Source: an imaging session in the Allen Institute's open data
# Layer 6 feedback neurons beat at four cycles a second when a still mouse sees stripes

In this mouse, a pattern gliding smoothly across a screen often drew a pulsing answer from the bottom of the visual cortex. The neurons that report back to the thalamus, together with the mesh of fibres around them, rose and fell about four times a second. The beat was large enough to see on single trials. It needed both a visual pattern and a still animal: it was almost absent on a grey screen, and it vanished when the mouse ran.

The population's account of the stimulus hardly changed either way. Pulsing or steady, the same narrowly tuned neurons responded with nearly the same average strength, although individual cells gained or lost. The stimulus seems to decide which of these cells fire, while stimulus and state together decide whether their output comes in packets.

## The circuit and the experiment

Visual signals reach primary visual cortex through the thalamus, and corticothalamic neurons in layer 6 send a large projection back. Other work shows that they excite thalamic relay cells directly and inhibit them indirectly, through the thalamic reticular nucleus and local interneurons. Their feedback can move relay cells from bursting towards steady firing (Spacek and colleagues, eLife, 2022). They are known for very sparse firing and sharp orientation tuning (Vélez-Fort and colleagues, Neuron, 2014).

Here the Ntsr1-Cre line placed the calcium indicator jGCaMP8s in these neurons in one five-month-old female mouse. Six planes, each 400 µm wide, were imaged about 14 times a second for an hour. Three planes, at nominal depths of 409, 455 and 494 µm, held 622 cell bodies after likely duplicates were removed. These depths are shallow for layer 6, so the cells' identity rests on the genetic label. Labelled cells were sparse in the first plane and crowded in the other two, so the first probably grazes the top of the layer. The other three planes, 33 to 83 µm below the surface, held fine labelled fibres.

The mouse had no task. It watched 1,093 two-second drifting gratings in eight directions, varying in contrast (5 to 80%) or drift rate (1 to 15 Hz, the number of stripes passing a point each second). There were also 27 blank trials and six minutes of grey screen midway, after which both sets of gratings were shown again. The mouse ran for about 7% of the hour. The listed stimulus times were one second late and were aligned to the screen's own timing signal. Deep fluorescence then reached half its peak about 60 ms after a strong grating appeared.

## A rhythm that needs both vision and stillness

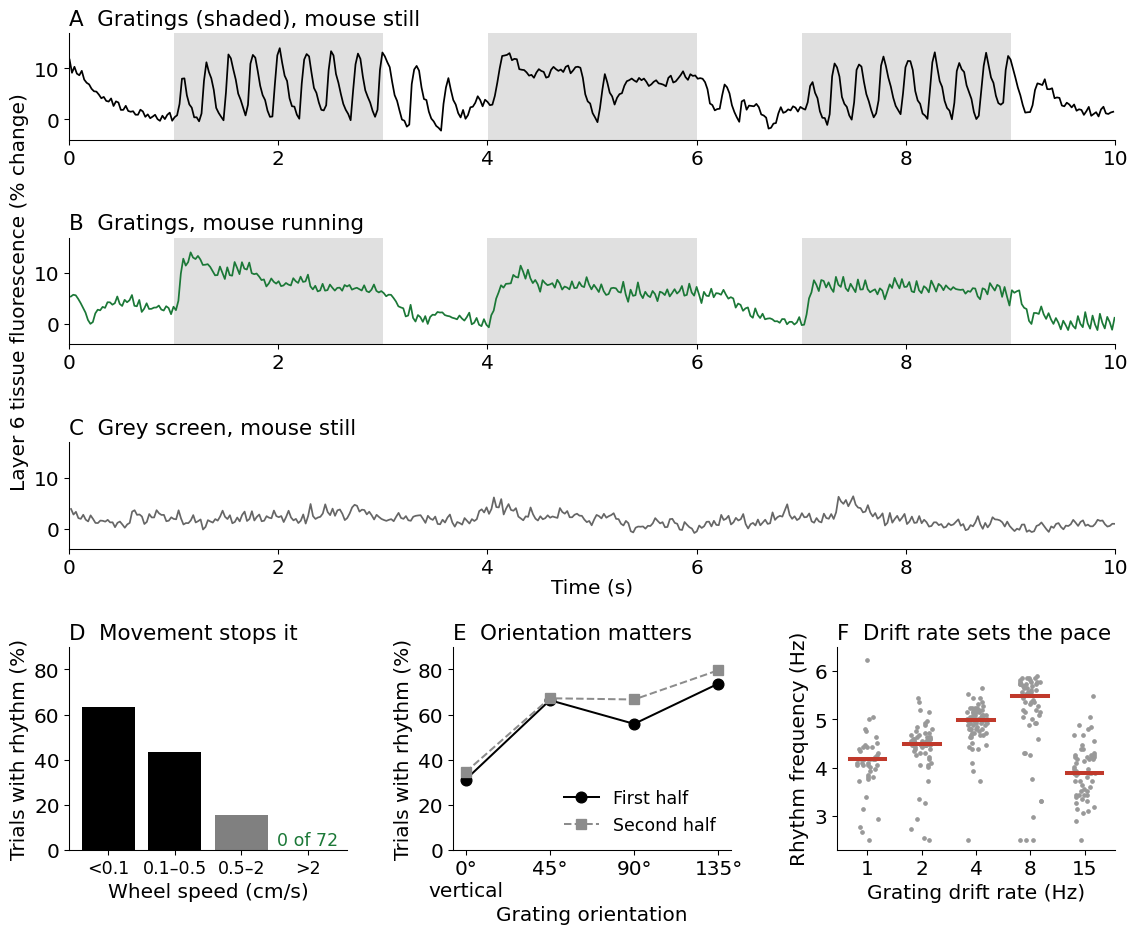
Panels A to C show ten-second examples of the pooled fluorescence of the labelled tissue between the deep cell bodies. A trial counts as rhythmic when this signal's fluctuation at 3 to 6.5 Hz, after the onset response, was more than about four times its usual grey-screen size.

When the mouse was still, 558 of 942 gratings (59%) evoked the rhythm. Its strength was graded, so a stricter or looser criterion gives 50% or 75%. The median frequency was 4.2 Hz. From trough to peak the tissue swung by about 12% of its fluorescence, twice the average rise that the grating produced. The whole field pulsed nearly together, with opposite edges on average no more than about 15 ms apart.

Stillness alone was not enough. The rhythm appeared on none of the 27 blank trials and in only 0.4% of the still time on the long grey screen. Vision alone was not enough either: none of the 72 gratings seen while running evoked it. Even fidgeting counted against it (panel D). It occurred on 64% of trials with the wheel essentially motionless, 44% with slight movement and 15% with slow shuffling. It also returned gradually after a run, appearing on 27% of still trials in the first ten seconds and 60% after twenty to forty seconds. That lag suggests a slowly fading state of arousal, although pupil size was not available to confirm it.

Rhythms of 3 to 5 Hz are known in mouse visual cortex (Einstein and colleagues, 2017) and have been tied to the loop between thalamus and cortex (Nestvogel and McCormick, 2022). A probable mechanism is that a volley from layer 6 recruits inhibition in the thalamus, relay cells rebound with a burst, and the burst starts the next cortical volley. Arousal would depolarise relay cells and prevent the rebound. This session shows that the cortical cells needed for such a loop take part. It does not show that they generate the beat. The dependence on stillness is also stricter here than in some earlier recordings, which found evoked rhythms in moving or aroused mice.

## The stimulus sets the odds and the pace

The rhythm was not a copy of the passing stripes. Gratings drifting at 1, 2, 4 and 8 Hz produced beats of 4.2, 4.5, 5.0 and 5.5 Hz (panel F). Each doubling of drift rate added a little under half a hertz, and a 4 Hz grating did not capture the rhythm at 4 Hz. At 15 Hz the trend broke and the beat fell to 3.9 Hz. The two halves of the session gave the same five values to within 0.2 Hz. No stationary pattern was shown, so motion itself may not be required.

Contrast mattered too. At 5% contrast, a third of still trials counted as rhythmic, mostly with irregular pulses at about 3.4 Hz. At 40 and 80% contrast, two thirds to three quarters did, at about 4.2 Hz. An oscillator with its own preferred period would behave this way if stronger input shortened its recovery between cycles. The slowing at 15 Hz would follow if such fast motion drove the pacemaking cells less well, but that is a guess.

Recent stimulation also seemed to count. The same strong 1 Hz grating evoked the rhythm on 71% of still trials when mixed with fainter gratings, but on 46% when mixed with strong, faster ones, perhaps through adaptation.

The end of a grating could also set the tissue ringing. This happened after 59% of 1 Hz gratings but only 5% of 15 Hz gratings. A slow grating may leave an afterimage that acts as a new stimulus, whereas a fast one averages to grey.

The least expected influence was orientation (panel E). Vertical stripes moving sideways evoked the rhythm on 33% of still trials, against 68% for the other orientations. The gap appeared in all four stimulus blocks and was far larger than in any of 2,000 shuffles. Vertical stripes were not a weaker stimulus for these cells: the average cell body brightened by about 14% for them and 13% for the rest. Something other than the amount of local activity therefore decides whether the beat takes hold. Sideways motion might provoke eye movements or mild arousal, or the bias might lie in the thalamus. This recording cannot choose between these ideas.

## The cells are strict about orientation and tolerant of contrast and speed

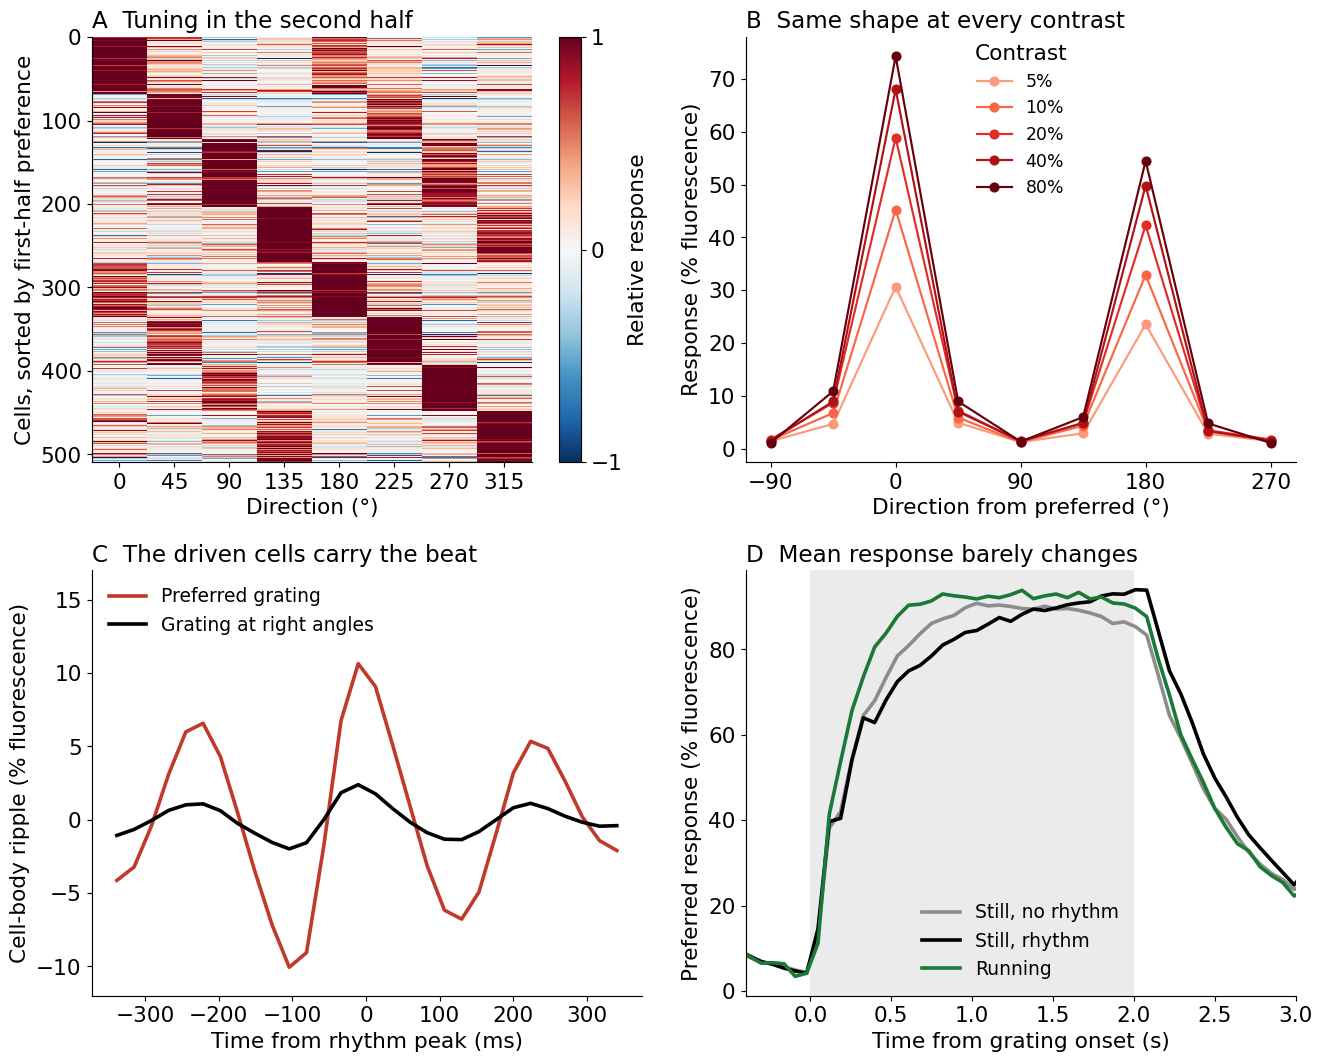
Gratings excited 510 of the 622 cells (82%). That is a lot for a cell type known for silence, but active cells are easier to find in an image, so it probably overstates the share in the whole layer. Most of these driven cells were nearly quiet on the grey screen.

Their tuning was narrow, as expected, and very stable. With each cell's best direction chosen in the first half of the session, its second-half response was a median 58% rise in fluorescence, after subtracting the glow of the surrounding tissue. Turning the grating by 45° left about a tenth of that, and turning it by 90° left 2%. Reversing the motion left 71%, so most cells cared more about orientation than direction. All eight directions were about equally represented. Between halves, 95% of driven cells kept the same best orientation and 82% the same best direction, where chance would give about 25% and 13% (panel A).

The cells needed very little contrast. At 5%, the median cell already gave 39% of its response to 80% contrast, and at 10% it gave 60%. The tuning curve kept its shape across this sixteenfold range (panel B). A readout of the population trained only on strong gratings identified the direction of a single 5% grating on 92% of trials.

Speed made little difference to the population. From 1 to 15 Hz, the mean preferred response stayed between an 80% and a 90% rise in fluorescence. Individual cells had mild speed preferences, which were less firmly fixed than orientation: 48% kept the same best rate between halves, against 22% by chance.

Earlier intracellular work found that the peak synaptic response of these neurons is already sharply tuned. That could help explain why raising contrast scales the response without widening it. A high firing threshold alone would let flanking orientations through as the input grew.

## The driven cells carry the beat without losing the message

A pulsing background could be an artefact of brain movement or blood flow. The cell bodies argue against that. On rhythmic trials, a cell shown its preferred grating rippled in time with the tissue, with an amplitude of about 8% of its resting fluorescence. With the grating at right angles, the ripple was under 2% (panel C). The ripple was larger for the preferred grating in 93% of driven cells, and the cells pulsed in nearly the same phase. Movement should brighten some cells while dimming others. An optical flicker should grow with brightness, yet undriven cell bodies, about 18% brighter than their surroundings, rippled only 2% more.

Each beat therefore involves mainly the cells tuned to the grating on the screen. The cost to their joint signal was small. Preferred responses averaged 5% lower on rhythmic trials than on other still trials with the same stimulus (panel D). Direction could be read correctly on about 99% of trials whether the mouse was still with a rhythm, still without one, or running. A harder test with only 20 cells gave 77% on rhythmic trials and 79% on the smoothest ones.

Individual cells were affected more than the average suggests. Among strongly driven cells, one in ten lost more than a quarter of its response on rhythmic trials, and one in ten gained more than a fifth. Each cell tended to change the same way in both halves of the session (correlation 0.8).

The rhythm is reported elsewhere to reduce visual responses. In these cells the average reduction was slight, at least as calcium reports it over two seconds. The likely consequence is that the thalamus receives much the same orientation signal in either state, but often in synchronous volleys when the mouse is at rest.

## Running leaves the average response unchanged

Running commonly boosts visual responses in the upper layers of mouse cortex. Here it only made them rise a little faster (panel D). Over the whole grating, preferred responses during running were 1.01 times those on nearby still trials, with a 95% interval of 0.95 to 1.04 across 15 bouts.

Single cells did change, though less than their fluorescence suggests. About 16% of strongly driven cells fell below two thirds of their usual response. Nearly all of these also dimmed during gratings that they ignored, as expected if running shifted them slightly out of focus. Allowing for this, 6 to 8% of cells fell that far, and a similar share responded more than one and a half times as much. Comparable stretches of stillness gave 1 to 3%. A cell's change in one set of bouts moderately predicted its change in the others (correlation 0.3 to 0.5).

Part of this change goes with the loss of the rhythm rather than with running itself. Cells that responded better on smooth than on rhythmic still trials also tended to gain during running (correlation about 0.5).

Mixed effects of behavioural state on this cell type have been reported before (Augustinaite and Kuhn, 2020). They could arise if arousal excites both these neurons and their inhibitory partners, with the balance differing from cell to cell. The bouts here were brief, and sustained running might act differently.

## Neighbours are no more alike than distant cells

Despite their shared beat, the cells formed no orientation map. Driven cells 20 to 50 µm apart in one plane shared a best orientation in 26% of pairs, against 25% with positions shuffled. Cells stacked above one another in adjacent planes did so in 24%.

Trial-to-trial fluctuations followed preference far more than distance. Their correlation averaged 0.12 between cells with the same best direction and 0.01 between cells tuned at right angles. Across all driven pairs it fell only from 0.06 at 30 to 60 µm to 0.04 beyond 200 µm. Similarly tuned cells may share inputs across the field, although a common change in gain would also link cells that respond on the same trials.

Depth did make a difference to direction. Reversed motion evoked a median 64% of the preferred response in the top plane, 67% in the middle and 84% in the deepest. The trend remained among strong, sharply tuned cells, so poorer imaging at depth is unlikely to explain it all. It may reflect a changing mixture of corticothalamic subtypes, but it rests on one plane per depth.

## A minority is active on grey and suppressed by gratings

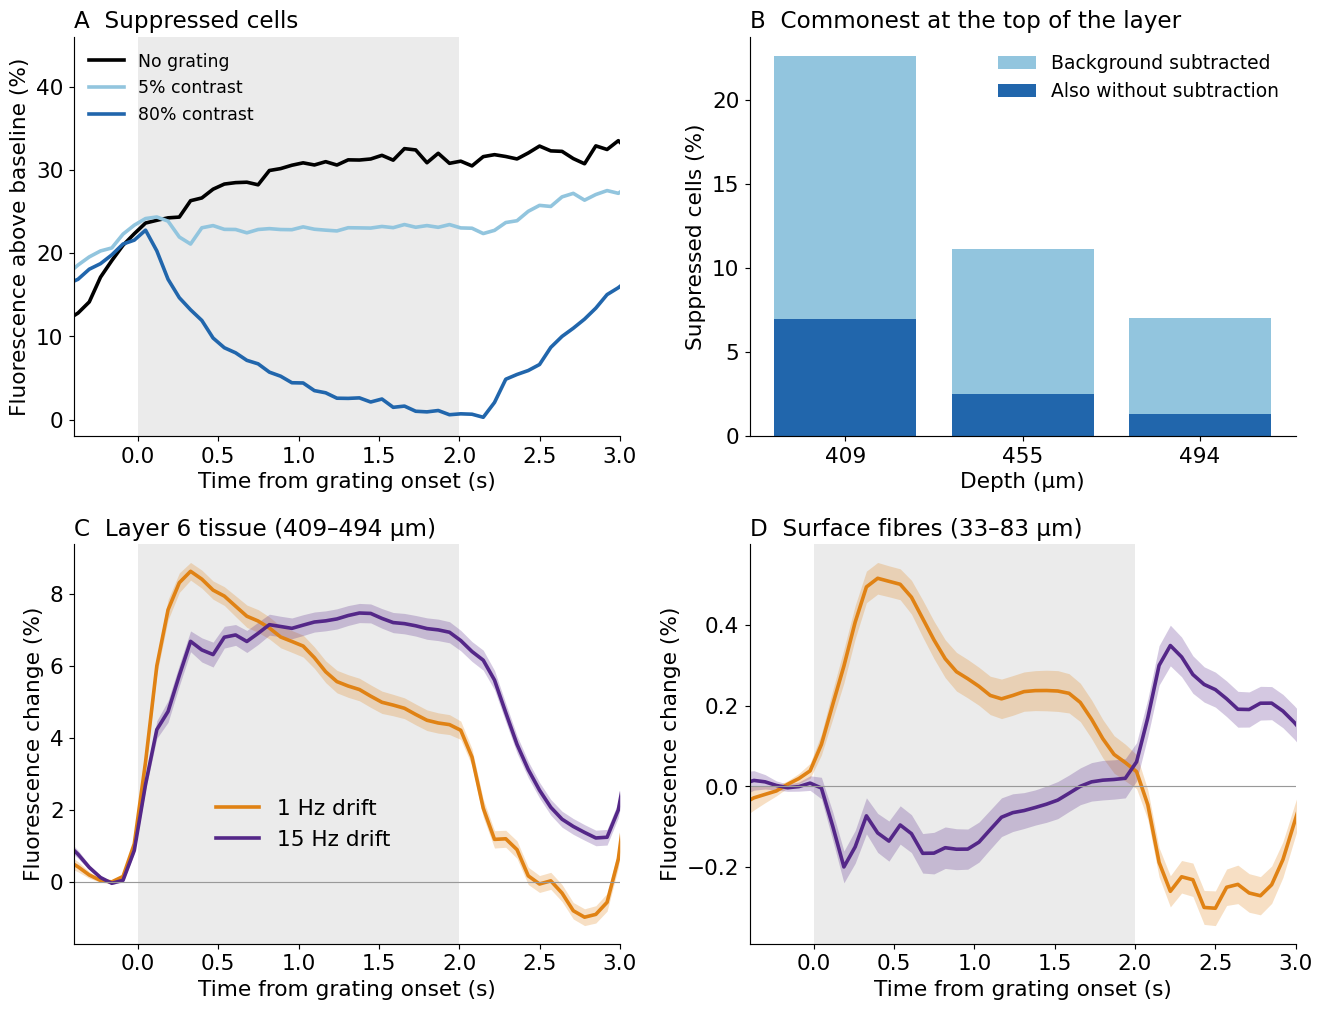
Seventy-three cells (12%) did the opposite of the rest. They were active when the screen was empty: 70% of them fluctuated at more than twice their noise level on the grey screen, compared with 12% of driven cells. Gratings turned them down further with each step in contrast (panel A). Their fluorescence averaged 30% above baseline on blank trials, 23% at the lowest contrast and 5% at the highest. All 73 were also suppressed when only still trials were counted. They showed no more of the rhythm than undriven cells did.

Suppressed cells were commonest at the top of the layer, making up 23%, 11% and 7% of cells from the shallowest deep plane downwards (panel B). The exact count is uncertain, because subtracting a brightening background can mimic suppression. With no subtraction at all, 18 cells still dimmed significantly against that rising background, and they followed the same depth gradient.

The probable cause is inhibition recruited by the visual response, which becomes visible in any cell that has ongoing activity to lose. They need not be a separate cell type. Either way, feedback does not simply switch on with a stimulus. Its balance shifts from a small group active on grey to a different group chosen by orientation.

## Fibres near the surface respond poorly to the fastest motion

The labelled fibres in and near layer 1 are presumably the upper branches of layer 6 neurons, although none was traced to its cell body. They carried weak but specific signals: 102 of 145 small patches distinguished between grating directions.

They did not simply echo the deep layer (panels C and D, which use very different scales). Deep tissue brightened by 6.2% for 1 Hz gratings and 7.0% for 15 Hz gratings. Surface tissue brightened by 0.28% for the slow gratings but showed no rise for the fast ones, and then rebounded when they ended. The difference held in both halves of the session and on trials without the rhythm. In tuned surface patches, the orientation-specific response at 15 Hz was about half of that at 1 Hz. In cell bodies it was 98%.

Each surface plane was imaged at the same instant as a deep one. A fixed leak of light between them cannot produce that difference, although leak may contribute to so small a signal. One possibility is that the neurons reaching the surface are a subtype that favours slower motion. Some may be suppressed cells, which also rebounded quickly after 15 Hz gratings. Another is that fast motion recruits inhibition that keeps activity from spreading into distant branches. This is the most tentative finding here.

## What remains open

These results come from one field of view in one mouse, with no recording from the thalamus. Similar rhythms grow much stronger once a stimulus is familiar (Gao and colleagues, Journal of Neuroscience, 2021). This mouse's earlier exposure is not documented, so its strong rhythm cannot be credited to learning. The rhythm was scarcer in the opening minutes, perhaps while the mouse settled, but it did not keep growing. It appeared on 58% of still trials in the first half of the hour and 62% in the second.

Unusual excitability in this transgenic animal also cannot be excluded, though the rhythm's near absence on grey argues against ongoing seizures. The decisive test would be to silence these neurons while recording the thalamus. If they help to make the beat, it should weaken or change pace. If they only follow it, it should carry on without them.

